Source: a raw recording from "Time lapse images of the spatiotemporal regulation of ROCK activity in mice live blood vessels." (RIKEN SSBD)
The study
Subcutaneous arterioles of living mice are imaged by two-photon microscopy before and after focal laser ablation. Mice carry FRET biosensors for ROCK, ERK or PKA, or a calcium sensor in smooth muscle; some receive fasudil, hexamethonium, atropine or PBS.

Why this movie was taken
It is one of several ROCK-sensor recordings under atropine (muscarinic receptor blocker; dose unknown, presumably given beforehand), alongside control and hexamethonium recordings. It shows one optical plane, 145 x 36 µm. Top: total sensor fluorescence (structure, not activity). Bottom: FRET/CFP ratio relative to baseline, blue 0.8 through green 1.05 to red 1.3 (higher = more ROCK activity), dimmed where signal is weak, grey where a detector saturated. There are 38 frames, 5.01 s apart, 0 to 184 s. Frames 1-10 are baseline; 11-13 are black (no images). Ablation, inferred to fall in this pause, was not imaged; imaging resumes at frame 14 (64 s). The saved target, presumably the ablation site, is 56% across and 39% down each panel. The sensor is not specific to smooth muscle. Ratios are uncalibrated and unreliable in burned tissue and flowing blood; focus or stage shifts are not corrected. Channel identities are inferred.

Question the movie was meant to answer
With muscarinic receptors blocked, do vessel shape and ROCK sensor ratio change after focal laser ablation, and if so where and when?

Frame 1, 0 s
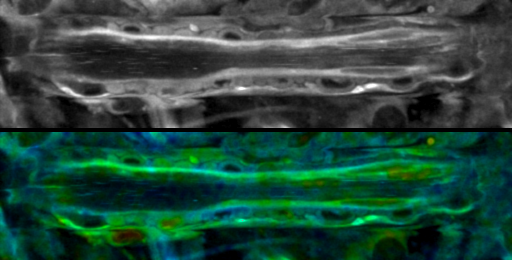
This is a living subcutaneous arteriole cut lengthwise: endothelium lines the lumen, and smooth muscle cells wrap around it. The bright inner band is probably endothelium with closely apposed muscle. The rounded profiles outside it fit circumferential muscle cells seen in cross-section, though the sensor cannot identify cell type; the dark ovals may be nuclei excluding it.

In such vessels, calcium activates myosin light-chain kinase to drive contraction, while RhoA-activated ROCK inhibits myosin phosphatase, so constriction can persist without continued high calcium. Acetylcholine can relax arterioles through endothelial muscarinic receptors and nitric oxide, or constrict muscle directly. Atropine should remove both influences, so the experiment asks whether injury still triggers ROCK activation and narrowing, locally or along the vessel.

For now the arteriole is intact and open. Short streaks in the lumen suggest blood cells passing during the scan. The lumen is about 12 µm wide in one segment and tapers to about 7 µm beyond it, perhaps reflecting uneven resting tone or an off-centre optical section. The presumed target lies near the inner wall of this narrower segment. The wall's ROCK ratio is mostly near baseline, as normalization largely dictates, so it does not measure absolute activity. Scattered higher patches in the wall and surrounding tissue are not yet evidence of a response.

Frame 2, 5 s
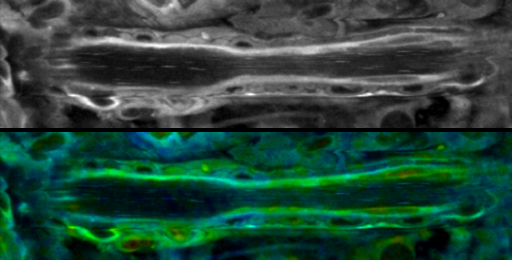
The arteriole stays open and perfused, and its muscle shows no visible contraction or relaxation over these 5 s. The wider segment is still about 12 µm across and the narrow one about 7 µm, and short streaks still suggest blood cells passing. The whole vessel moves a few micrometres together with its surroundings, while cell outlines outside the wall change shape. That fits the tissue moving slightly through the optical plane, probably from breathing or pulsation, rather than active vessel movement. The far end beyond the narrow segment now shows a clearer, darker lumen with thinner inner walls, so some of its earlier narrowness was probably an off-centre cut.

The higher ROCK ratios largely travel with the same structures: a rounded cell just outside the wall, a neighbouring wall profile and the inner wall near the far end. They are therefore unlikely to be purely random noise, but could reflect cell or optical differences rather than ROCK activation. This motion sets a caution for later: small changes in apparent diameter or ratio need not be responses.

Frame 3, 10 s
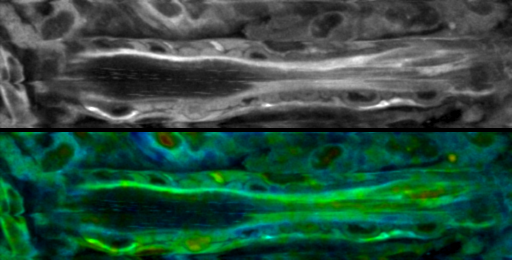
The narrow segment has probably not constricted; the optical plane now seems to graze its wall instead of cutting through its lumen. Its dark lumen has largely been replaced by wall signal drawn into lengthwise strands, as expected where a section skims endothelium, whose cells usually lie along the flow. True constriction should pull the wall inward, yet the outer borders stay about as far apart as before, the wider segment is still about 12 µm across, and its blood-cell streaks continue. The whole vessel has also shifted several micrometres with its surroundings, and different cell profiles, some with dark probable nuclei, have come into view outside the wall.

More of the narrow segment now reads slightly above baseline, highest toward the far end where the inner wall was already raised. Because different wall is being compared with the baseline, this is not good evidence of ROCK activation. Before injury, then, tissue motion alone can mimic narrowing here; the wider segment is the safer reference.

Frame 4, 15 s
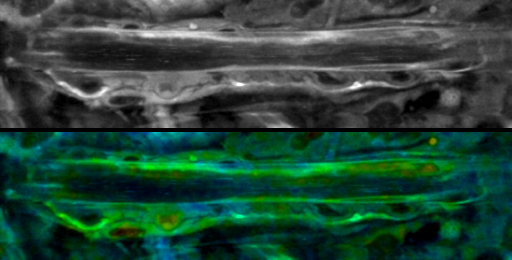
The narrow segment's lumen has returned as a continuous dark channel about 6-7 µm wide carrying blood-cell streaks, which strengthens the view that its loss at 10 s was a grazing section rather than constriction. The wider segment now looks only about 8 µm across, down from roughly 11-12 µm, yet its outer borders remain about as far apart. One inner wall has become a broad, diffuse band, as expected from an oblique cut through endothelium and adjoining muscle. The wider segment is therefore not the safe reference I suggested.

Vessel and neighbouring cells have shifted together about 8 µm lengthwise and 6 µm across, so this is bulk tissue motion, not muscle shortening. The rounded wall cell with a raised ROCK ratio moved with them and stayed high, so it is a persistent local difference. The modestly raised, patchy ratio in the broadened wall probably reflects newly sampled tissue, and gives no clear evidence of ROCK activation.

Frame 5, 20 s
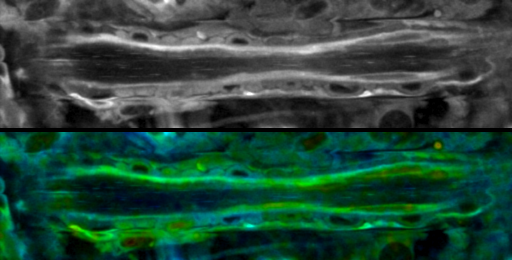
The tissue has shifted by another 2-3 µm and carried the optical plane closer to the vessel's middle, so the arteriole's apparent widening is probably not relaxation. The broad inner wall at 15 s has sharpened into a thin line, and the wider segment's lumen again measures about 10 µm, with blood-cell streaks continuing.

In this cleaner section the arteriole has a waist of about 5-6 µm between two wider segments. There, the inner wall bows inward while the outer border stays fairly straight, leaving a thicker wall. Thickening fits muscle that is locally more contracted, since a wall of constant volume must thicken as its lumen narrows. This favours uneven resting tone, though a slightly off-centre cut could add to it. The presumed target lies at this waist, so narrowness there after injury would not itself show a response.

ROCK ratio remains near baseline, slightly higher along parts of the waist and far end. The raised patch in the rounded wall cell has shrunk as that cell's profile leaves the plane, so this is not evidence of falling ROCK activity.

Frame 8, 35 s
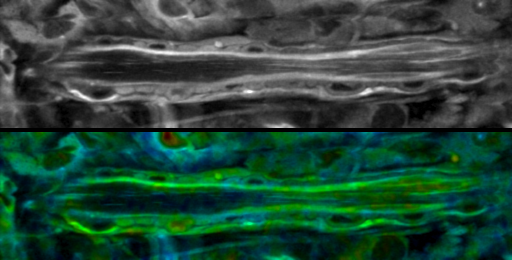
The arteriole shows no convincing constriction, even though by 35 s its wider segment looks only about 8 µm across and its waist about 5 µm. Through 30 s, cells on opposite sides of the vessel had drifted largely together. By 35 s, one wall and the tissue beyond it had shifted about 5 µm lengthwise and 2-3 µm toward the opposite wall, which stayed nearly still. Circumferential muscle cannot readily slide the walls past each other; tissue motion while the frame was being scanned probably sheared and compressed the image, though real deformation by the surroundings is possible. Blood-cell streaks continue.

At the far end, lengthwise strands again suggest a grazed wall. The waist persists, but one side straightened at 25 s, so optical position contributes more to its shape than I implied.

The raised ROCK ratio stays with the same rounded wall cell and the far-end wall. A newly exposed, dim cell interior outside the vessel reads high, but its weak signal makes ROCK activation doubtful.

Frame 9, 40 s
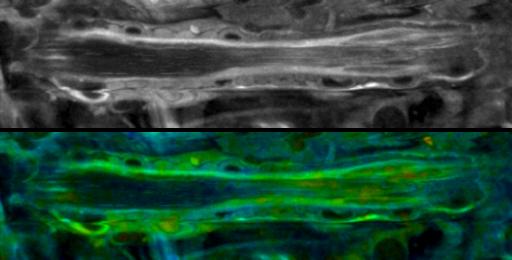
The arteriole has probably not dilated, although the wider segment now measures about 10 µm across and the waist about 7 µm. The wall that had slid at 35 s has come back about 6 µm lengthwise and 4 µm outward, while the opposite wall moved only about 2 µm. Such a quick reversal weakens the idea of lasting deformation and supports motion during scanning.

The less mobile wall offers a further clue: a thin horizontal break crosses it, and a bright crescent around a dark profile seems to appear twice. The tissue probably jumped mid-scan, so part of this wall was imaged twice; its apparent thickening is not muscle contraction.

Beyond the waist the plane probably grazes the wall, since diffuse signal and lengthwise strands partly fill the lumen. Small ratio rises there are therefore ambiguous. The rounded wall cell keeps its raised ROCK ratio, while a newly exposed dim profile outside the wall is too weak to show activation.

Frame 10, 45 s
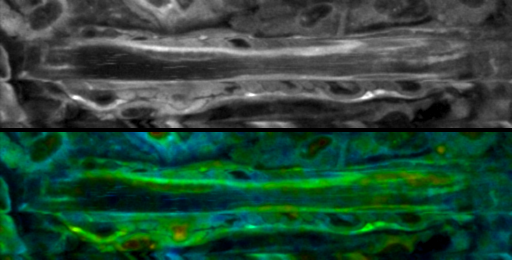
The arteriole remains open and perfused, and it shows no convincing constriction before injury. Its wider segment measures about 8 µm, down from 10 µm, and its waist about 6 µm, but a faint second band inside one wall suggests an oblique cut through that wall. Muscle profiles on both sides have shifted together, roughly 2 µm lengthwise and 2 µm across. Fibres outside the vessel that looked straight at 40 s, probably collagen bundles, now zigzag, which strengthens the case for tissue motion during scanning. The break across the neighbouring wall has gone, and its cell layers look continuous again.

The rounded wall cell and the far-end wall keep their raised ROCK ratios. Newly exposed dim interiors outside the wall, some probably nuclei, also read high, so weak signal or local sensor properties remain likelier than activation.

In this last baseline frame, muscle tone shows no clear trend. After injury, persuasive constriction would need to persist beyond these swings, with the outer wall drawn inward around a clear lumen.

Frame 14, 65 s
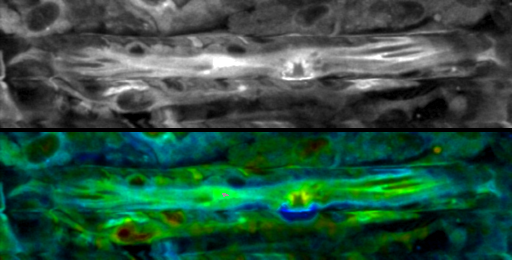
The arteriole has constricted strongly during the pause: the lumen that stayed open along its wider segment in every baseline frame has collapsed there. Opposing muscle nuclei near the waist now lie about 9.5 µm apart, against roughly 13 µm in nine of ten baseline frames, and beyond the burn the outer wall has pulled away from neighbouring tissue, leaving dark gaps. Cells outside the vessel look much as they did before injury, so a change of depth cannot explain the loss.

Bright lengthwise strands fill the former lumen on both sides of the burn, probably endothelium folded together as circumferential muscle shortens, and some dark probable nuclei look rounder. Blood-cell streaks are no longer visible, so through-flow has probably stopped. A dark core with a ragged bright rim, about 9 µm across, marks tissue probably burned during the pause, about 7 µm from the saved target.

Paired high and very low ratios at the burn probably reflect damaged tissue or sensor. The vessel wall stays near its baseline ROCK ratio, while a cell outside it, opposite the burn, is already about 6% higher. Contraction is therefore already strong while the sensor's rise is small, which fits an early calcium-driven phase, although calcium is not reported here.

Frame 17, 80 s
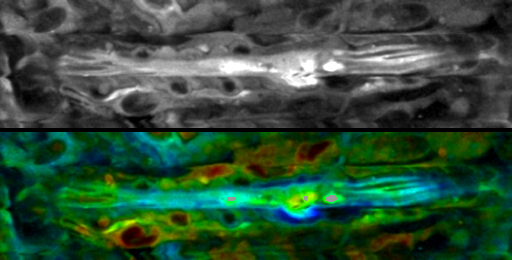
The arteriole is holding its constriction. Bright lengthwise strands have filled the lumen in every frame for 15 s, opposing muscle nuclei near the waist stay about 10 µm apart instead of 13 µm, and on the formerly wider side the inner band has thinned from about 8 to 6 µm. Around it, wall profiles look plumper and scalloped, with rounder dark probable nuclei, as expected of shortening circumferential muscle. The outer wall remains drawn in, with dark gaps between it and its surroundings, so the strands are best read as folded endothelium.

ROCK ratio rises in the outer wall and in cells outside the vessel. The cell opposite the burn reaches about 1.14 by 70 s and 1.17 by 80 s, from 0.97 before injury. Tissue on the same side but 20-35 µm along the vessel climbs from 0.95 at 65 s to 1.08, mostly after 70 s, as if the signal spreads through the tissue, perhaps by factors released from damaged cells. The inner band instead falls about 5% below baseline, so the response is not uniform.

Bright rounded bodies about 3-4 µm wide appear beside the burn by 75 s, and one remains: possibly trapped blood cells, membrane blebs or debris. Near-saturated signal makes their ratio uninformative.

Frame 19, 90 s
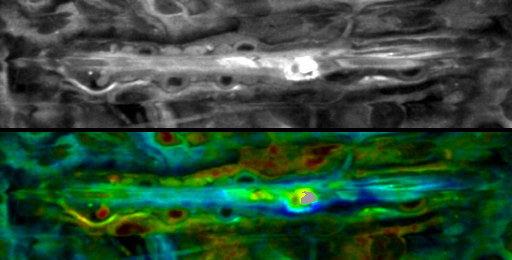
The arteriole is holding its constriction. Lengthwise strands still fill the lumen on both sides of the burn, now for 25 s, and opposing wall nuclei lie about 9.3 µm apart, the closest yet. The last 1 µm is within tissue motion: fibres newly visible outside the vessel show the plane has shifted, and the inner band's edge has blurred.

ROCK ratio stays raised in the outer wall and the cell opposite the burn, but no longer clearly climbs, so the response may be levelling off. Rounded muscle profiles in one wall read modestly high in their brighter bodies, better evidence than dim interiors. Nucleated muscle nearer the burn, whose ratio was low before injury, rose by only about 5-10% and is already easing in one wall, so activation does not simply fall off with distance.

The burn is now a compact, saturated mass around a small cavity, with the separate bright body gone or merged. Bright material persists nearby in the former lumen, perhaps adherent blood cells or debris. A dim low-ratio strip lengthens beyond the burn, probably damage or weak signal rather than ROCK inhibition.

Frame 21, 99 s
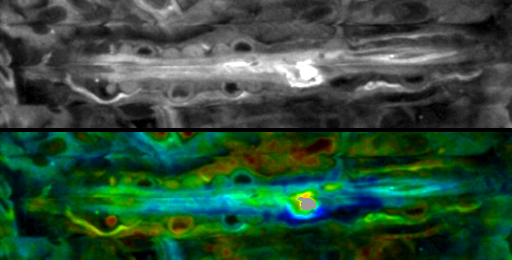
The arteriole stays constricted, and the apparent separation of its walls is probably not relaxation. Opposing wall nuclei move from about 9.5 to 11.5 µm apart, still below the usual 13 µm, but the burn shifts about 1.5-2 µm outward along with the nearby wall while the opposite wall barely moves. Wall cells were also sheared at 94 s, so tissue motion during scanning is likelier. Strands still fill the lumen without a clear channel reopening, now for about 35 s.

ROCK ratio remains raised in the outer wall and neighbouring cell, without a clear climb, supporting a plateau. One rounded muscle profile about 35 µm from the burn stays high as its interior brightens, making weak signal a less likely explanation. The wall at this place already read somewhat high before injury, about 1.06 in its brighter part against 1.13 now, so only part of its signal is a response. Closer in, at about 17-20 µm, nucleated profiles in both walls have returned close to their own low pre-injury ratio after a small rise.

The low-ratio zone beside the burn deepens and now flanks it on both sides. This could reflect spreading cell damage, sensor loss or burn autofluorescence; a local fall in ROCK activity cannot be excluded.

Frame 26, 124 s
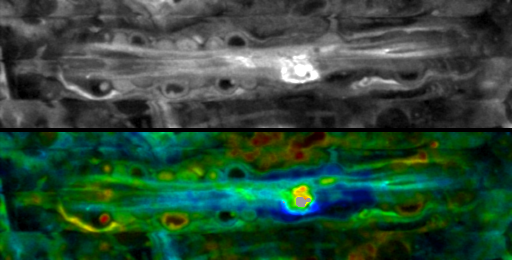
The arteriole is still mostly constricted, but the segment farthest from the burn, toward the formerly wider side, is starting to reopen. From 109 s, darker gaps keep separating its lengthwise strands about 45-60 µm from the injury, and by 124 s the inner band there has broadened from about 8 to 10 µm. Relaxing muscle would let folded endothelium spread like this. Opposing nuclei nearer the burn are about 12 µm apart, wider than in any frame since injury, though the tissue still jumps mid-scan and depth may add to the change. Muscle profiles stay plump, and no clear blood-cell streaks return.

ROCK ratio does not fall with this loosening. The cell opposite the burn remains near 1.16-1.19 apart from one dip during tissue motion, as high as at 80-99 s, while stretches of outer wall ease only slightly. The muscle profile 35 µm away stays high in its brighter rim. Beyond the burn, another nucleated muscle profile about 30 µm away has kept a raised rim since about 85 s, having shown none before injury, so activation reaches muscle on both sides. The low-ratio zone around the burn persists, consistent with lasting damage.

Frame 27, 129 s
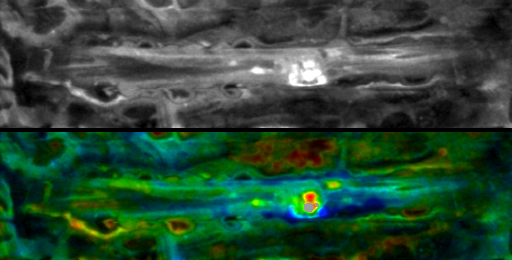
The arteriole is reopening on its formerly wider side: a dark channel about 4-6 µm wide, probably lumen, now runs between its inner walls from roughly 25 to 55 µm from the burn. It continues the loosening of the strands farther out, so muscle there is probably relaxing. A change of depth may sharpen the step within 5 s, because nuclei in both walls are cut flat or partly repeated and the tissue probably jumped mid-scan. Cells outside the vessel still look much as they did before injury, so depth alone is unlikely to explain both the lumen's 65 s absence and its return. No clear blood-cell streaks return.

Closer to the burn, and beyond it, strands still fill the vessel, so constriction persists there. A bright 3-4 µm body in the narrowed lumen may be an adherent cell or debris.

The inner band returns toward baseline ROCK ratio on the reopening side as its folds open, but stays low beyond the burn; different wall is also being sampled. The muscle profile about 35 µm away and the cell opposite the burn remain high.

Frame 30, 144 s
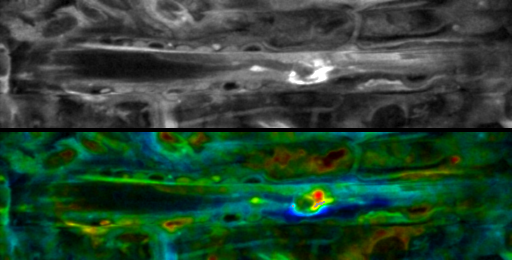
The arteriole clearly has an open lumen on its formerly wider side. The dark channel persists for 15 s and grows from about 4-6 to 7-9 µm, with smoother edges and a thin, sharp inner wall opposite the high-ratio muscle profile. A wall thins as relaxing muscle lets its lumen widen, so this fits continued local relaxation. The high-ratio wall flattens and moves about 2 µm inward in this frame, and opposing nuclei nearer the burn briefly swing back from 13 to 11 µm, so tissue motion distorts the exact width.

The lumen tapers toward the burn, and strands still fill the vessel beyond it, where the outer wall remains drawn in. Constriction is therefore lasting longer at and beyond the injury than on the reopening side. A bright body stays about 15 µm from the burn, favouring adherent material over passing cells. The wide channel shows no blood-cell streaks, so flow may be slow or blocked.

ROCK ratio stays high in the flattened muscle profile and modestly raised in rounded muscle across the lumen, so reopening does not require ROCK there to return to baseline.

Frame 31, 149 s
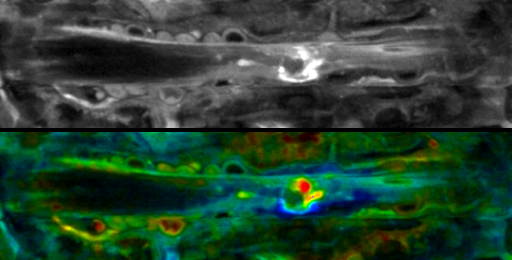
The arteriole's formerly wider side now shows an open lumen about 10-12 µm across, up from roughly 7-9 µm and within its baseline range, so any constriction remaining there is small. Reopening has been under way since 129 s, but sudden relaxation is unlikely to explain the whole of this step. One wall's nuclei move about 4 µm outward and 5-6 µm lengthwise, while the other wall shifts less, so tissue motion during the scan probably stretched the vessel's apparent width. Muscle profiles in both walls still look plump and rounded. The high-ratio profile about 35 µm from the burn is round again, so its flattening at 144 s was probably a sectioning effect.

The lumen still fades into strands about 25 µm from the burn. The bright body remains about 15 µm away, having moved with the injury, which supports adherence. No blood-cell streaks return.

ROCK ratio stays high in that muscle profile and in several bright rounded bodies across the lumen, but near its own baseline in nucleated muscle closer to the burn. Raised ROCK activity and a wide lumen therefore coexist here.

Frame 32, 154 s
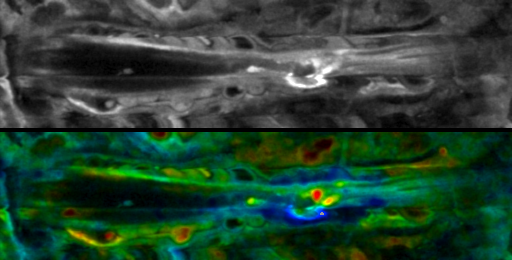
The arteriole's formerly wider side stays open, with little sign of renewed constriction. Nuclei in both walls, the adherent bright body and the burn move together by about 3 µm lengthwise and 2 µm across, yet opposing nuclei remain roughly 13-14 µm apart, their pre-injury spacing. The lumen is still at least about 10 µm wide, though a scan break crossing it makes its exact width unreliable. Muscle profiles in one wall look slanted, more likely sheared by this motion than relaxing.

A faint dark channel, about 2-3 µm wide and seen in earlier frames too, still runs past the bright body almost to the burn. The vessel beside the injury is therefore strongly narrowed without being fully sealed, while strands still fill it beyond the burn. A small body appears in the lumen for the first time, perhaps a blood cell or debris, and does not establish flow.

ROCK ratio remains high in the muscle profile about 35 µm away and modestly raised across the lumen, while nucleated muscle nearer the burn stays near its own baseline.

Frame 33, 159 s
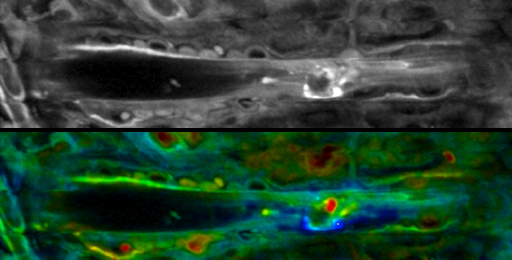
The arteriole's formerly wider side is now convincingly open, about 12-13 µm across and at or slightly above its baseline maximum, so little constriction can remain there. The scan break that crossed this lumen is gone, leaving one smooth dark space, and opposing nuclei are back to about 13.6 µm apart. Nuclei, the adherent body and the burn all move together by about 4 µm lengthwise and 3-4 µm across, so motion helps this frame's clarity, but the widening over the past 30 s, with the nuclei regaining their spacing, fits real relaxation on this side.

Toward the burn, the lumen narrows against a broad, diffuse wedge of wall on the injured side. Local contraction or swelling could thicken that wall, although its lack of a sharp inner edge suggests an oblique cut.

A small lumen body appears about 8 µm nearer the burn relative to the wall. If it is the same one, it is drifting slowly; its compact outline, without streaks, fits sluggish flow.

ROCK ratio remains raised in the muscle profile about 35 µm away and in rounded cells across the lumen, so its activation still outlasts any narrowing there.

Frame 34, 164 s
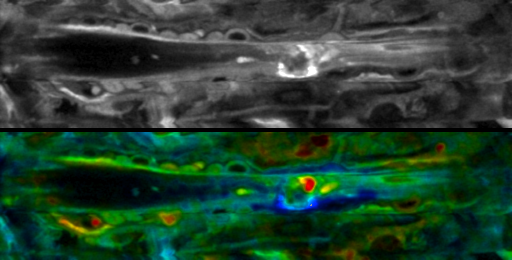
The arteriole's formerly wider side stays open, about 12 µm across, and its slight loss of width is unlikely to be renewed constriction. The burn and adherent body move together by about 7 µm lengthwise and 6 µm across. The injured-side wall moves with them, while nuclei in the opposite wall travel roughly 2 µm less. A break also cuts the injured-side wall, flattening its nucleus near the burn, so motion during the scan probably compressed the apparent width.

Blood here is probably nearly stationary. An elongated lumen body keeps its slant and, once the tissue shift is removed, moves only about 1-2 µm in 5 s. A second body has become clearer beside it. If the first is the same cell, this strengthens the case for stalled flow, perhaps because of obstruction or narrowing elsewhere.

ROCK ratio remains high in the muscle profile about 35 µm away and modestly raised across the lumen, without a clear decline. The diffuse wall wedge and low-ratio zone beside the burn persist.

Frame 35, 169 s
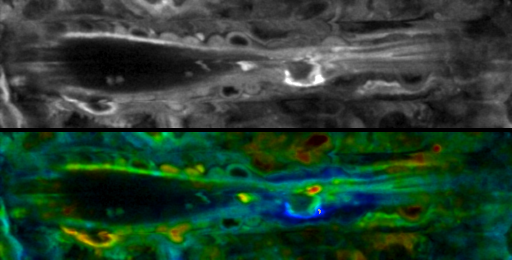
The arteriole's formerly wider side remains open and shows no sign of constricting again. Its lumen now measures about 13-15 µm, above the baseline maximum of about 12.5 µm, so this side may be dilating. Part of the gain since 164 s is motion: the nucleated muscle profile in the injured-side wall moves about 3 µm outward and 3 µm lengthwise, while the opposite nucleus moves roughly 1 µm outward in the same direction. The injured-side nucleus, flattened at 164 s, is round again, and a new scan break crosses the lumen. If dilation is real, pressure building behind the narrowed injury or relaxing muscle could cause it.

Several lumen bodies now appear in a new arrangement, including a close pair and one drawn into a zigzag by the scan. I cannot match them confidently to the earlier two, so my case for nearly stationary blood was too strong; their compact outlines still fit slow flow.

ROCK ratio stays high in the muscle profile about 35 µm from the burn and in rounded cells across the lumen, while the diffuse wall wedge and low-ratio zone persist near the injury.

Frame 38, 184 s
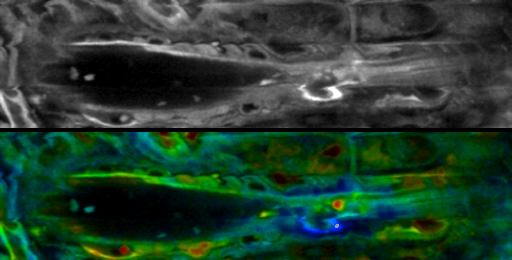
The arteriole's formerly wider side ends the recording open and dilated, about 15-17 µm across against at most 12.5 µm before injury. Its lumen widens through 174 and 179 s to 184 s, and opposing muscle nuclei separate from 14 to about 15 µm, beyond their baseline range of roughly 11-14 µm. Both walls and the burn moved together by about 5 µm in each direction, so focus and scan motion may exaggerate it. Muscle relaxation, or pressure behind a narrowed injury, could explain the dilation.

The lumen's dark tip now reaches the adherent body, so reopening is advancing toward the burn. Beyond the burn, strands still fill the vessel and its outer wall remains 2-3 µm drawn in, so constriction there has lasted to the end. Lumen bodies change position between frames yet stay compact, fitting slow rather than stalled flow.

ROCK ratio remains high in the muscle profile about 35 µm from the burn, at about 1.18 in its brighter part against 1.06 before injury, and in a nucleated muscle profile about 30 µm beyond the burn. It softens in rounded cells across the lumen, and the cell opposite the burn has declined to about 1.08. Under atropine, then, injury still triggers constriction and ROCK sensor rises, and reopening on one side does not require every muscle cell's ratio to fall. This recording alone cannot show what atropine changed.

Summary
In arterioles, calcium drives smooth muscle contraction, and ROCK can prolong it by inhibiting myosin phosphatase [PMC12650322]. From 0 to 45 s, this vessel was open and carried blood-cell streaks. Apparent lumen width swung between about 8 and 12 µm in its wider segment, largely because tissue moved through the optical plane.

By 65 s, a burn marked the waist and the arteriole had constricted: its lumen was filled by strands, probably folded endothelium, opposing muscle nuclei had closed from about 13 to 9.5 µm, and the outer wall beyond the burn had pulled away from its surroundings. Extravascular cells kept their appearance, so focus cannot explain this. ROCK ratio rose in outer-wall profiles and cells outside the vessel by 70-80 s. In the cell opposite the burn it stayed high until about 139 s, then eased from about 1.17 to 1.08 by 184 s.

The formerly wider side loosened from 109-124 s, had a lumen at 129 s, was within baseline width by 149 s and dilated to about 15-17 µm at 184 s, with motion perhaps adding to the gain. Beyond the burn, strands still filled the vessel and its outer wall stayed drawn in to the end.

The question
Yes, both change. With atropine present, the vessel constricts on both sides of the burn before imaging resumes, stays constricted for about a minute, then reopens on one side only. The ROCK sensor ratio rises after ablation in outer wall and neighbouring cells, appearing later in tissue farther along, and persists to the end in two muscle profiles, about 35 µm to one side of the burn and 30 µm to the other. The first of these was already somewhat high before injury. The inner band falls slightly at first, and nucleated muscle about 20 µm from the burn shows only a small, brief rise.

In two control recordings and three other atropine recordings of this series, the vessel also closes after ablation and reopens first on one side of the burn. Reopening is visible by about 95 s in the controls and between about 105 and 175 s with atropine, counting this movie. So muscarinic signalling is not required for the constriction. Slower reopening is possible, but vessels differ and the recordings are too few to tell. The first moments after injury were missed.

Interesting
1. ROCK ratio stays high in muscle profiles about 30-35 µm from the burn, while nucleated muscle 17-20 µm away rises only briefly. Muscle cells may differ in signalling, or nearer ones may be damaged. Moderate confidence in the pattern, low in its cause, because one profile was raised beforehand. Muscle-specific sensors, a ROCK-insensitive sensor and volume imaging would test it.

2. Constriction and ROCK ratio follow different time courses: the lumen is closed at 65 s when the ratio has barely risen, and scalloped muscle with a raised ratio borders an open lumen at 149-184 s. Calcium may start the contraction and ROCK act later, while pressure behind the narrowed injury or neighbouring relaxation widens the vessel. High confidence in the order, low in the cause. Simultaneous calcium, pressure and phosphorylated myosin measurements would help.

3. A bright body stays about 15 µm from the burn, and late lumen bodies are compact rather than streaked. This could mean adhesion, perhaps an early thrombus, with slowed flow. Moderate confidence in adherence, low in its identity. Platelet and leukocyte labels with plasma dye and line scans would test it.

